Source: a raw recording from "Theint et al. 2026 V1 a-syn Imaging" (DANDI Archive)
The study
Lewy body dementias involve alpha-synuclein aggregates in cortical neurons and impaired visual perception. The authors inject primary visual cortex (V1) of Thy1-jRGECO1a mice with alpha-synuclein pre-formed fibrils, which seed aggregates, or a control solution, and image the awake mice through a cranial window over the following months.

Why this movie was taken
It is one of many recordings of spontaneous and visually evoked activity. Mouse 600, 3 months after injection (fibrils or control not stated), awake and head-fixed; upper layers of V1. jRGECO1a is a red calcium indicator that brightens when neurons fire; it does not report aggregates. Left: fluorescence. Right: dF/F against each pixel's 30th percentile, black 0% to white +71%; faint flickering grain is photon noise. By protocol, gratings drifting in one of 8 directions were shown to the opposite eye for 1 s, then 3 s of gray; onsets and directions are not in the file. The clip is an excerpt, 0 to 59.6 s, 150 frames, each averaging 4 raw frames (0.4 s). Pixels 1.1 µm. Frames were aligned, but depth motion and bleaching remain uncorrected.

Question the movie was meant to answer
Which cells or processes change in fluorescence while gratings are shown, when, and how strongly?

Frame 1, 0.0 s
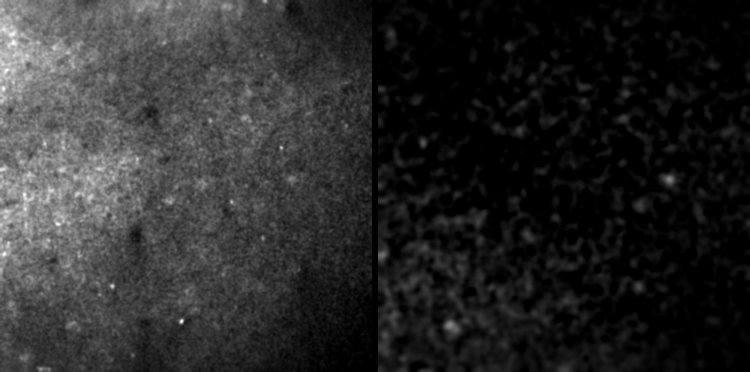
This is upper-layer primary visual cortex in an awake mouse, where excitatory neurons lie within a dense mesh of dendrites and axons, the neuropil. Input from thalamus and other cortical areas depolarises these cells. When they spike, calcium enters through voltage-gated channels and binds jRGECO1a, which brightens within tens of milliseconds. In V1 of anaesthetised Thy1-jRGECO1a mice its half-decay is only about 110 to 180 ms (PMC6181368), so each 0.4 s frame sums over a burst and about 80 to 90% of a signal should be gone one frame after firing stops. In mouse V1, many neurons prefer particular drift directions, while locomotion and arousal scale activity broadly. The recording therefore probes which cells respond to gratings, and how strongly, in cortex that may or may not carry seeded synuclein aggregates; the indicator cannot show these.

At the start the network is mostly quiet. Resting fluorescence comes largely from diffuse neuropil with few distinct somata, and the dark gaps are probably blood vessels. The tiny bright puncta have no matching dF/F rise; they are probably jRGECO1a held in lysosomes, a known feature of this indicator (PMC4846379). Two compact, soma-sized spots stand about 50% above baseline over quiet surroundings, one in the lower left and one right of centre, probably neurons that fired just before the clip began. A weak, diffuse elevation in the lower-left neuropil could be the end of the same activity. Without onset times, none of this can be assigned to a grating.

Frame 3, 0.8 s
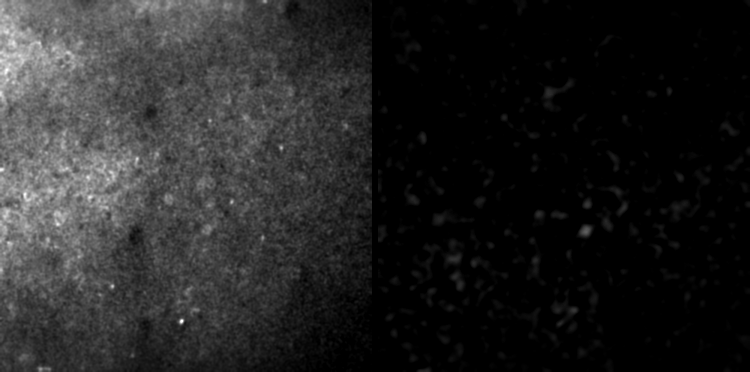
The upper-layer network falls to near-baseline by 0.4 s and stays sparse at 0.8 s, as expected when few neurons are being driven strongly enough to fire bursts. The diffuse elevation in the lower-left neuropil mostly disappears in the first 0.4 s. Both soma-sized spots drop from about 50% to near 10% above baseline in the same step and are lost by 0.8 s.

That drop fits calcium clearance and indicator unbinding in this mouse line, where the signal halves in under 200 ms. The calcium-insensitive puncta keep their contrast through the step, so a change of focus is an unlikely cause. The reading of the two spots as neurons that had just fired is therefore strengthened.

One compact, soma-sized spot near the centre rises by about 30% at 0.8 s over flat neuropil and matches a faint cell body. It may have fired a few spikes, although one weak frame is thin evidence. There is no coordinated rise that would suggest a grating response.

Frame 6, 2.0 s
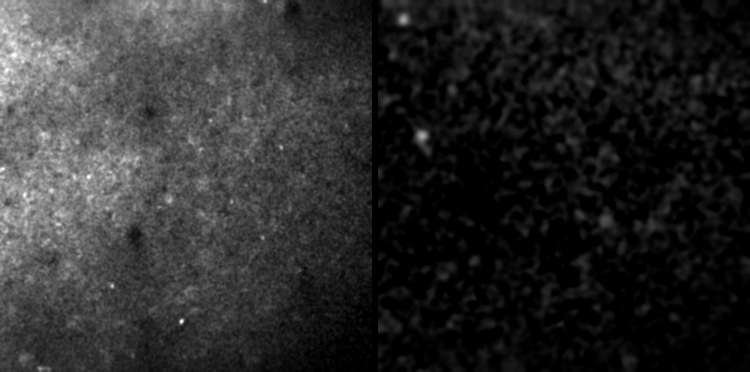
The upper-layer network goes through a brief, weak rise in activity. Neuropil dF/F begins to lift at 1.2 s, peaks at 1.6 s mainly over the upper half of the field, with little change below, and is falling by 2.0 s. Neuropil pools calcium from many dendrites and axons, so a shared volley of input, from a grating or a shift in arousal, would look like this. The calcium-insensitive puncta keep their contrast, which argues against a change of focus.

Against this background, two somata on the left side appear at 1.6 s, each about 50% above baseline, and hold that level at 2.0 s. Because this indicator loses most of its signal within one frame, holding level means that both neurons are still firing at 2.0 s. The lower one matches a bright spot in the raw fluorescence. Several spots near the centre mostly fade within one frame, as brief bursts should. The central spot from 0.8 s was gone at 1.2 s, which also fits a few spikes rather than sustained firing.

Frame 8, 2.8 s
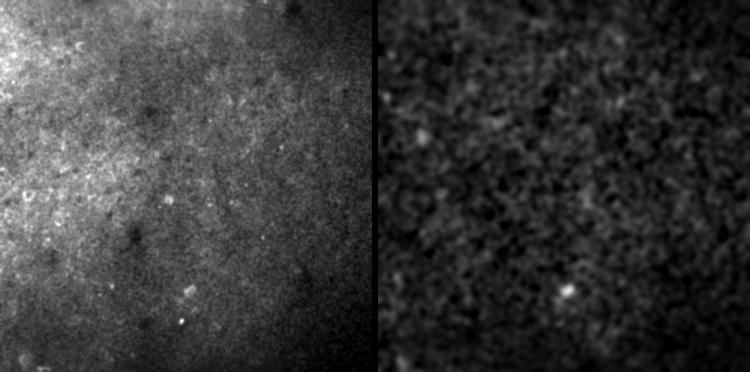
A second shared rise follows the one at 1.6 s, and one neuron now stands out. Neuropil dF/F lifts first over the upper half of the field at 2.4 s, then reaches the lower half by 2.8 s. The two rises are about 1.2 s apart, too close for separate gratings on a 4 s cycle. One grating's onset and offset, or fluctuating arousal, could produce both. The calcium-insensitive puncta hold their contrast within a few percent, so a focus shift need not be invoked.

The new cell, below centre, jumps from about 20% to about 70% above baseline within one frame, the strongest dF/F in the field, and its soma becomes distinct in the raw fluorescence. A spike burst fits well, because the surrounding neuropil rises by only a few percent.

The lower of the two left-side cells dips slightly at 2.4 s and then holds its level at 2.8 s. That is 1.2 s after it lit up, much longer than indicator decay, so it is still firing. The upper one falls by half at 2.4 s, which suggests that its burst ended near 2.0 s.

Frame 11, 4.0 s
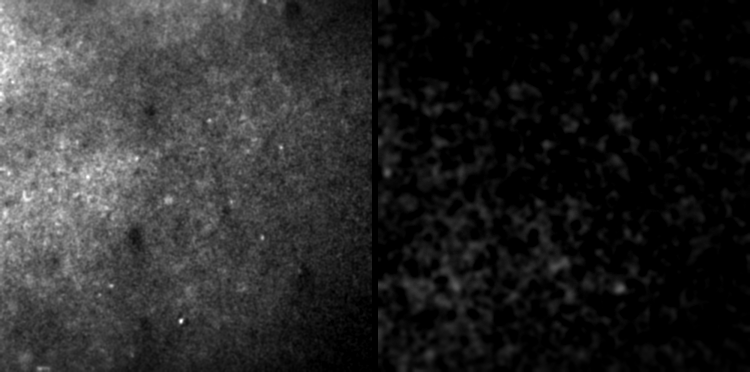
The second network-wide rise peaks at 3.2 s, about 18% above baseline averaged over the field and strongest in the left and lower neuropil, then subsides from the upper right at 3.6 s. By 4.0 s most of the field is back at baseline, with only a weak residue in the lower-left. Shared synaptic input that ends near 3.6 s explains this, since jRGECO1a in these mice clears within about one frame; the calcium-insensitive puncta keep their contrast, so no focus shift is needed. The rise lasts about 1 s, the length of one grating, although its onset cannot be confirmed.

The cell below centre fades in steps through 3.2 and 3.6 s and is nearly lost by 4.0 s. That is slower than the indicator decays, so its firing probably tapers off over about a second rather than ending in one burst.

Two neighbouring somata on the left brighten together at 3.2 s, each to at least 50%, about 30% above their surroundings. The upper matches a ring-like soma and begins to fade at 3.6 s; the lower holds through 3.6 s. Both then drop in one frame, with the neuropil, as cells driven by the same input should.

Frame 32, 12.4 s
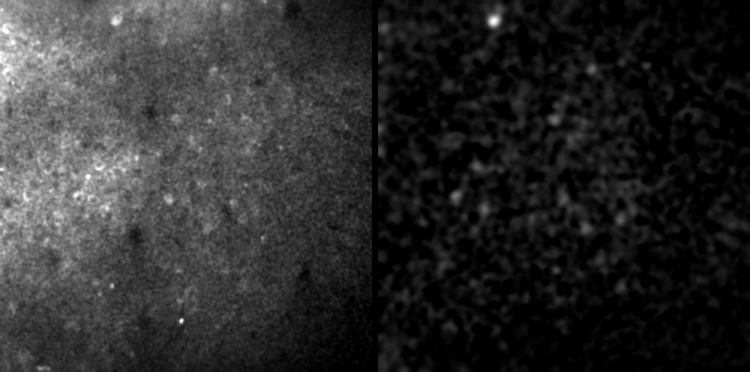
The network answers twice more on the same beat: neuropil rises across the field to about 19% at 7.2 s and 26% at 11.2 s, one and two 4 s cycles after the 3.2 s peak. Each rise is largely over within 0.8 s, as expected if a volley of visual input drives it and then stops. A grating is now a good candidate, though smaller rises at 4.4 and 12.0 s lie off the beat.

The two responses recruit partly different neurons. At 7.2 s two neighbours just below centre jump to about 85 and 100% and stay high at 7.6 s, yet neither exceeds its surroundings at 11.2 s, which suggests selectivity for one grating. An upper-left cell joins both. A right-side neuron also joins both; at 11.2 s it doubles its fluorescence, having begun to brighten at 10.4 s, ahead of the neuropil. A lower-left cell flares only at 11.2 s.

Other firing is independent of the beat. A left-side soma lights up at 6.4 s and stays bright for about 2 s, long enough to mean sustained spiking. At 10.0 s two left-side cells brighten over dark neuropil; the lower fades within one frame, the upper fires on to 11.2 s. A ring-like soma near the top brightens at 12.0 s and stays bright at 12.4 s as neuropil falls, its own late firing.

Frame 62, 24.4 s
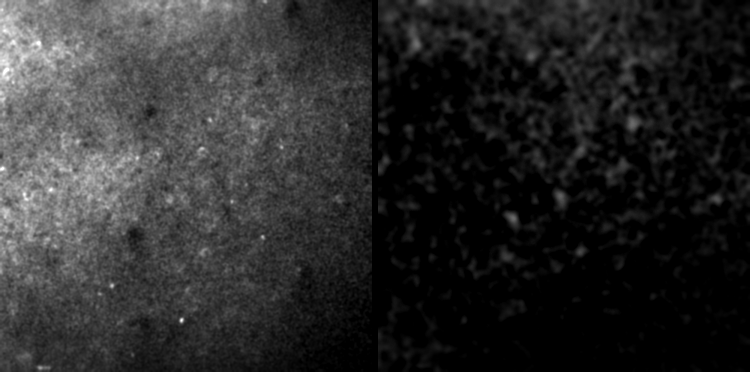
The network keeps the 4 s beat: field-wide neuropil rises peak at 15.2, 19.2 and 23.2 s, three, four and five cycles after the 3.2 s peak, each 16 to 20% above baseline, and it is quiet again by 24.4 s. That regularity favours grating-driven input. An off-beat rise at 12.8 s and smaller ones at 20.8 and 22.0 s show that spontaneous or arousal-related activity runs alongside. Drops within one frame are what jRGECO1a should show here when input stops, and the calcium-insensitive puncta keep their contrast at 24.0 and 24.4 s, so the darkening is quieting, not lost focus.

Individual neurons differ. The right-side cell responds strongly at 19.2 to 19.6 s but adds nothing to its surroundings at 15.2 or 23.2 s. A ring-like soma right of centre jumps to about 70% at 23.2 s and falls stepwise to 24.0 s, slower than indicator decay, so it fires through the response. A cell below centre fires repeatedly, at 20.8, 21.6 and 23.2 to 24.0 s, dropping near baseline at 21.2 s.

Some of the strongest firing is off the beat: one cell near the top doubles its fluorescence for a single frame at 12.8 s, one just left of centre peaks at 16.8 s over dark neuropil, and another near the top flares at 18.4 s.

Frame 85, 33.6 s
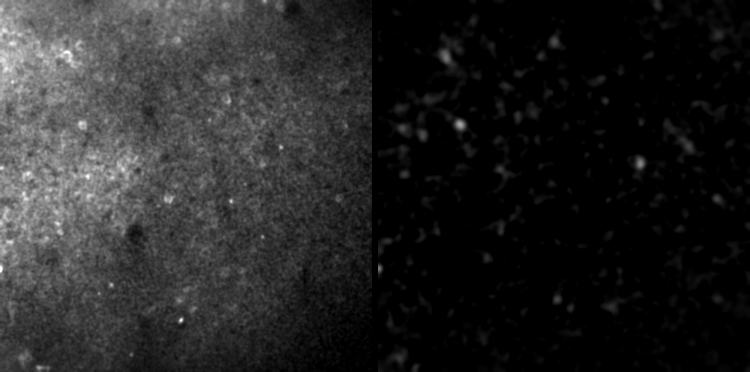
The network first fires together off the beat. At 24.8 s, 1.6 s after the last beat, about 17 somata light up at once in one frame, mostly in the upper field, and neuropil rises by about 18%. Activity stays raised until 27.6 s, with the expected beat at 27.2 s barely standing out. A change of arousal or a movement of the mouse is a likely cause, since no grating should appear at that point of the cycle.

The strongest shared response so far comes at 31.2 s, seven 4 s cycles after the 3.2 s peak: neuropil rises by about 27% and 15 to 19 somata join. Neuropil returns to baseline between 31.6 and 32.0 s, as quickly as this indicator allows, with the calcium-insensitive puncta unchanged or slightly sharper. A lower-left cell and the lower of two left-side neighbours are near their maximum at 31.2 s, while the upper neighbour and the right-side cell peak at 31.6 s. The last two are still 50 to 75% above baseline at 32.0 s, so they fire on after the shared input ends.

Other firing is independent. A ring-like upper-left soma is bright from 29.2 to 30.0 s, dims at 30.4 s over quiet neuropil and flares again at 32.4 s. A cell below it stays elevated from 32.8 to 33.6 s, so sustained firing is likely.

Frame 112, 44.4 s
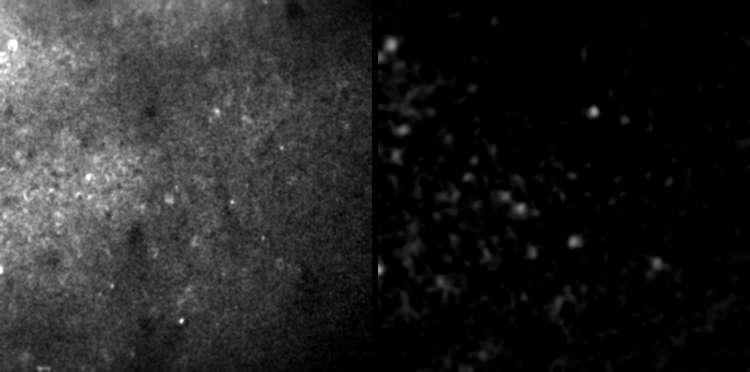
The network responds on three successive beats, peaking at 35.2, 39.2 and most strongly 43.2 s, eight, nine and ten 4 s cycles after the 3.2 s peak. That further strengthens the case for grating-driven input. Between them the neuropil is mostly dark, with small rises at 40.8 and 42.0 s. The return to baseline by 44.0 s is as fast as jRGECO1a allows. The calcium-insensitive puncta lose contrast clearly only at 41.6 s, a brief movement that is over by 42.0 s.

The largest somatic response comes at 39.2 s from the two neighbours just below centre: one reaches about 175% and the other about 95%, both still high at 39.6 s. They last fired together this strongly at 7.2 s, exactly eight cycles earlier. With eight directions, that would fit the same direction coming round again, if the order is fixed. At 43.2 to 43.6 s only one of the two responds strongly, joined by the right-side cell, an upper-left cell, one near the left edge still bright at 44.0 s, and about ten others, roughly as many as at 31.2 s.

One left-side neuron fires ahead of the large rise: it reaches 65% at 42.0 s, holds that level through 43.2 s and drops by 44.0 s, so it spikes for well over a second. Its neighbour joins only briefly at 42.0 to 42.4 s. An upper-left edge cell is modestly raised from 43.2 to 44.4 s.

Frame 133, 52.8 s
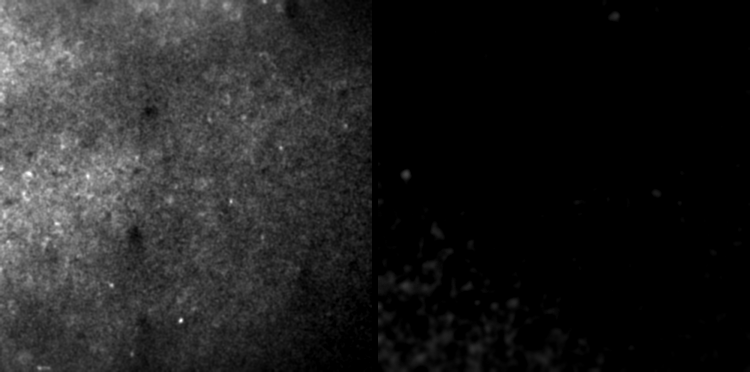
The network responds on the next beat at 47.2 s, quiets by 48.8 s, then stays raised from 49.2 to 51.6 s with its peak at 51.2 s, twelve 4 s cycles after the 3.2 s peak. The later part fits a grating. The earlier part falls between beats, so arousal or spontaneous input probably carried activity into the response, much as at 24.8 to 27.6 s. Neuropil drops to baseline by 52.0 s and a little below it at 52.4 s; the calcium-insensitive puncta stay sharp at 52.4 s, so this is quiet cortex rather than lost focus.

Two upper-left neurons fire through the off-beat part. The lower is bright from 49.6 to 50.8 s; the upper reaches the field's strongest dF/F at 50.4 s, then dims stepwise to 51.6 s, slower than indicator decay, so its firing tapers. A lower-right soma is raised from 49.2 to 50.0 s, peaking at 49.6 s, and again more weakly with the shared response.

The right-side cell leads the 47.2 s response, bright from 46.4 s, and fires again at 50.8 s, doubling its fluorescence at 51.2 and 51.6 s before falling to about 50% at 52.0 s. Its repeated firing near these beats makes it a strong candidate for a visually driven neuron. One cell near the left edge stays slightly raised to 52.8 s, possibly firing on its own.

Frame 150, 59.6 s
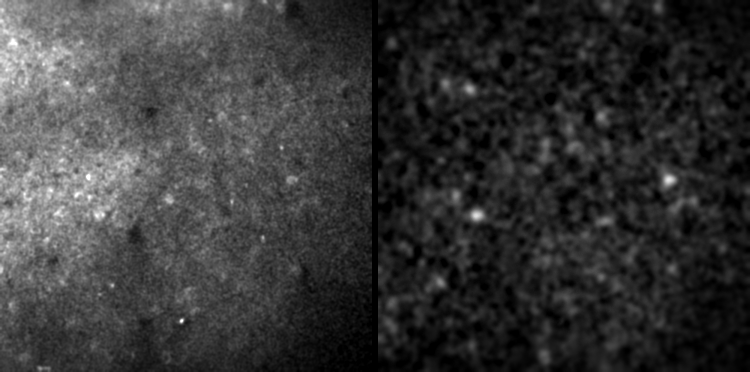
The network gives its weakest on-beat response at 55.2 s, thirteen 4 s cycles after the 3.2 s peak, fading at 55.6 s and gone by 56.0 s, then closes the clip with a stronger one: neuropil is nearly dark at 58.4 s and raised across the field at 59.2 s, one cycle later. That recurrence favours grating-driven input, though without onset times it remains an inference. Neuropil is dimmer but still raised at 59.6 s, a gentler fall than most earlier ones. Because this indicator clears within about one frame, that suggests input was still arriving.

Between beats, single neurons fire alone. One left-side cell is bright at 53.2 and 53.6 s, and a neighbour follows at 53.6 to 54.4 s. A ring-like upper-left soma brightens at 57.2 s, peaks at 57.6 s and is back at baseline by 58.4 s, a good spiking candidate. Another left-side cell lights up at 58.4 s over dark neuropil and peaks at 58.8 s, before the final rise.

During the final response, several neurons join. Two neighbouring left-side cells are bright at 59.2 s; the upper fades at 59.6 s while the lower holds at about 70%, so it is still firing. An upper-left cell that joined earlier beats is bright again. The right-side cell rises modestly at 59.2 s and strongly at 59.6 s, late in the response; its decay is not seen.

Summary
Upper-layer V1 neurons receive visual and arousal-related input through dense neuropil. Those driven to spike take up calcium, which jRGECO1a reports. Over the minute, the network responded once per 4 s stimulus cycle: field-wide neuropil peaked at 3.2 s and every 4 s after that up to 59.2 s, in all 15 cycles. The average peak was about 18% above baseline, against 1 to 4% through most of the cycle, and the response lasted about a second. Two black-screen recordings, one from this mouse, had almost no such periodicity, so gratings very probably drive it. Onset times remain unknown.

Individual neurons joined selectively, some reaching +100 to +175%. Others fired off the beat, and at 24.8 s and 49.2 to 50.4 s many did so together, probably with arousal or movement. Neuropil collapsed within one frame because this indicator halves in about 110 to 180 ms in anaesthetised mice of this type (PMC6181368); firing that dims over a second is therefore tapering activity. Calcium-insensitive puncta kept their contrast through the collapses and clearly lost it only at 41.6 s, so depth motion was not a major cause.

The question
The movie answers this well for timing and partly for cells. Neuropil changes most consistently, peaking between 7 and 27% above baseline on every cycle. In other mice, too, neuropil answers gratings more reliably than neighbouring cells (PMC5519560). The brightening grows with resting fluorescence, so stray stimulus light is not its main source. Of the 200 most active soma-sized spots, 44 were locked to the 4 s cycle, about 18 of them peaking with the neuropil response; in the black-screen recordings none or one was locked. Clear responders include a right-side cell (7.2, 11.2, 19.6, 31.6, 39.2, 43.6, 47.2, 51.2 and 59.6 s), two neighbours below centre (7.2 and 39.2 s, one also 43.6 s), an upper-left cell, and a left-side cell that joins most cycles. The bright puncta gave no matching response. Without the direction log no cell's tuning can be assigned, and nothing here separates fibril-injected from control cortex.

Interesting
1. The pattern of responding cells repeats every eight cycles, 32 s. Among locked cells, response patterns eight cycles apart correlate at about 0.3, while other spacings give -0.28 to 0.03. Two of three other grating recordings also show an excess at eight cycles; the two black-screen ones do not. With eight directions this suggests a fixed order and direction-selective firing. Confidence is moderate, since only seven pairs of cycles fit in the clip. Test it against the direction log and with shuffled order.

2. Some neurons lead the shared response: the left-side cell by 1.2 s at 42.0 s and the right-side cell by 0.8 s at 46.4 s. This could be spontaneous bursting, arousal, or anticipation of a regular stimulus. Confidence is low. Jittering the interval between gratings, with running and pupil recorded, would distinguish these.

3. The off-beat burst at 24.8 s recruited about 17 somata, as many as a strong grating response, and the 27.2 s response then barely rose above raised activity. A brief arousal or movement event may compete with visual drive. Confidence is low from one case. Align many such bursts to pupil and running, and compare the response that follows.

